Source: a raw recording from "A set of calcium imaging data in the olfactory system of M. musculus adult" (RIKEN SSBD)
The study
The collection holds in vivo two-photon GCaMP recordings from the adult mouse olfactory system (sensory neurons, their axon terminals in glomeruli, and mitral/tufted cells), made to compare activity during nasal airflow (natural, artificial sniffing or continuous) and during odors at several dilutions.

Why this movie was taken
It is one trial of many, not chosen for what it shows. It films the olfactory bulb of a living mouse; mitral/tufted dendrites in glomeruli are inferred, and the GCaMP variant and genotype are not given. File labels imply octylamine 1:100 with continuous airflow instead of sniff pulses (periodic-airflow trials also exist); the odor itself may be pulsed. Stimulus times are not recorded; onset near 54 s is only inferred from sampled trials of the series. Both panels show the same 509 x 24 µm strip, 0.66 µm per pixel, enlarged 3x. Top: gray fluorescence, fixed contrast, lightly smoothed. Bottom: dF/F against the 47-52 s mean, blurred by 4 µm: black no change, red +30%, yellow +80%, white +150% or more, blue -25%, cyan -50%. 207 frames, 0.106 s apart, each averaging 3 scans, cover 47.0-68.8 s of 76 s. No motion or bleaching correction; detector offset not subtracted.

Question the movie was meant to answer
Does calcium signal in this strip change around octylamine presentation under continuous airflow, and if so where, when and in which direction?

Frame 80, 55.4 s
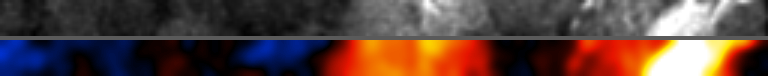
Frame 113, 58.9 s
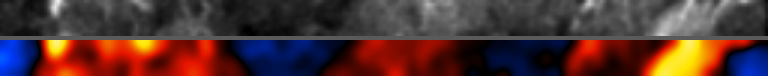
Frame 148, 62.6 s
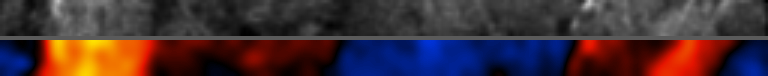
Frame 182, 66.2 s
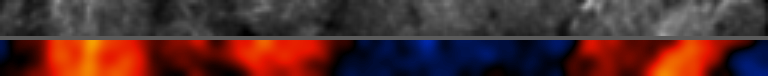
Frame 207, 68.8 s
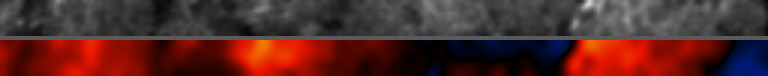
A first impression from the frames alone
One glomerulus seems to use different cellular elements for the odor pulses and for the after-response. Seen: the first burst (55.0 s) fills the territory fairly evenly. By the second burst (55.7 s) discrete edge spots brighten, and they stay the hottest points until about 60.7 s. They fade by 61.3 s, with one remnant. The refill after about 61.4 s is even, without those spots, and by 63.2 s its hottest element is a thin process crossing a part that was comparatively weak between the edge spots during the pulses. It stays hottest for several seconds. Inference: pulse input and the offset or rebound response may engage different cells of one glomerulus, such as tufted or juxtaglomerular cells versus a mitral cell's thick dendrite. Other work describes odor-offset responses in some bulbar neurons, but a split inside one glomerulus would be more specific. A focus change at the switch, or slow calcium clearance in the spots, could mimic part of this.

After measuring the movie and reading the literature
One glomerulus: different parts for pulses and aftermath
In one patch of a mouse's smell centre, small bright spots at the edges stand out during the odor pulses and a thin strand through the middle stands out in the long glow afterwards, in all four trials of the same patch.

What could not be tested comes first: there is no z-stack, cell label, stimulus trace, blank trial or second glomerulus with this pattern, so cell identity, mechanism and generality are open.

Octylamine drives a glomerulus-sized territory at the left of this strip in three phases: a burst at 54.9 s, nine further pulses until about 60.5 s, then a slow glow from about 61.5 s. Different places lead the pulses and the glow. At the later pulses two edge spots reach dF 0.62 and 0.46 while the central process (0.19) equals the tissue beside it (0.18). In the glow the process is 0.22 against 0.14 beside it, and the spots are 0.21 and 0.08. Over four trials, both spots exceed their surroundings at 36 of 36 pulses, and the process exceeds its flanks in 131 of 132 glow frames. Pixels chosen in trial 10 reproduce the reversal in trial 9. With resting brightness regressed out, pulse and glow maps are negatively related in 4 of 4 trials, even with the edges left out (-0.26 to -0.37).

Three results limit this. One spot keeps a response in the glow, masked in dF/F by its bright resting level. In the two periodic-airflow trials that spot is larger in the glow than at the pulses, so its preference there is only relative to suppressed surroundings. And I had read the opening burst as sharing its elements with the glow; corrected for brightness and edges, the match is moderate in two trials (0.57, 0.53) and weak in two (0.18, 0.08), and the process does not stand out in the burst in dF/F. The burst does lack the edge spots. The first reader's 'fairly even' description stands.

A focus swap is unlikely because most neighbouring anatomy stays in register, although correlations dip where activity changes. Slow clearance explains the remnant in the spots, not the rise of the process. A single nonlinear population is hard to reconcile with a threefold change in spot amplitude at equal neuropil signal, but facilitation in similar cells is not excluded. Averaging and display scaling apply to all phases alike.

I infer separate cells, perhaps tufted or juxtaglomerular cells at the rim and a mitral or tufted apical dendrite in the middle; the rim spots could belong partly to a neighbour.

The nearest paper opened, PMC3578271, reports separate ON and OFF juxtaglomerular cells around glomeruli; sister-cell diversity is also in print. What is left is one glomerulus in which rim spots lead pulses and a central process leads the aftermath. The source paper could not be opened.

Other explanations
- Focus or z-shift (about 4%). Against: neighbouring anatomy mostly keeps r 0.8-0.98 with offsets under about 0.6 px. Counter-measurements: the x490-650 patch falls to 0.71 at burst 1 in periodic trials, and the far-left patch shows up to 2 px and r 0.7, where activity itself changes. A shift would have to recur in all four trials. No z-stack, so not formally tested.
- Slow calcium clearance in the spots (about 5% as the whole cause). It contributes: raised troughs, remnant at 61.3 s. It cannot make the process rise over its flanks afterwards.
- One nonlinear population (about 7%). Against: at neuropil dF about 0.2, spot A is 0.17 in burst 1 and 0.54-0.66 in later pulses. Facilitation, or need for phasic drive, in otherwise similar cells is not excluded.
- Spots belong to a neighbouring glomerulus (about 15-20%). Partly against: the neighbour x155-235 is more active in periodic trials, the spots in continuous trials.
- Brightness scaling: F0 correlates with the maps, so raw map correlations mislead; the pulse/after split survives its removal, the burst-1/after match largely does not in periodic trials.

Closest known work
Nearest: PMC3578271 (opened, passages). Juxtaglomerular neurons in mouse: 85% ON, 12% INHIBITED, 3% OFF, most within 20 um of the border of the glomerulus, ON and OFF cells in one field. Same: different elements around glomeruli carry ON and OFF. Left as new: the two sets resolved in and at the rim of one glomerulus, with a central process rather than somata carrying the after-response.
PMC6597857 (opened, passages): sister tufted and periglomerular cells of one glomerulus differ in latency and duration; single inhalations, no ON/OFF split in the passages read.
PMC5890244 (opened, passages): sister M72 mitral/tufted cells show diverse excitation and inhibition; first sniffs only.
PMC8059884 (opened, passages): facilitating, adapting and suppressive glutamate input and slow returns, per whole glomerulus.
PMC4219419 (opened, passages): cell types and nearby interneurons differ in temporal pattern.
PMC3610170 (opened, passages): apparent offset responses can follow sniff bursts; whole glomeruli.

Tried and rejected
My own earlier reading, onset and aftermath share elements: raw map r 0.71-0.87, but much of this is shared brightness. High-passed interior maps match F0 (0.71, 0.68, 0.80, 0.77) as well as or better than the after map (0.68, 0.68, 0.63, 0.49), and F0-corrected interior r is 0.57, 0.53, 0.18, 0.08. Dropped as a claim.
Controls for map comparison: glomeruli x345-480 and x640-740 keep the map from burst 1 to later pulses (r 0.68-0.98), but x640-740 is partly saturated (5-10% in burst 1), and weakly responding x155-235 gave only 0.07 and 0.54 in continuous trials, so the control fails where signal is low. x240-330 and x155-235 also show negative pulse/after correlations in whole or part, where the overall response changes sign or is weak.
Territory saturation 0.02% during pulses, none otherwise. No repeated consecutive frames. Averaging 3 scans per frame, smoothing and clipping act equally on all phases and cannot move the hottest element; they do blur burst 1, which rests on one peak frame. dF/F scaling does hide spot A. The excerpt ends at 68.8 of 76 s, so the end of the glow is unseen.

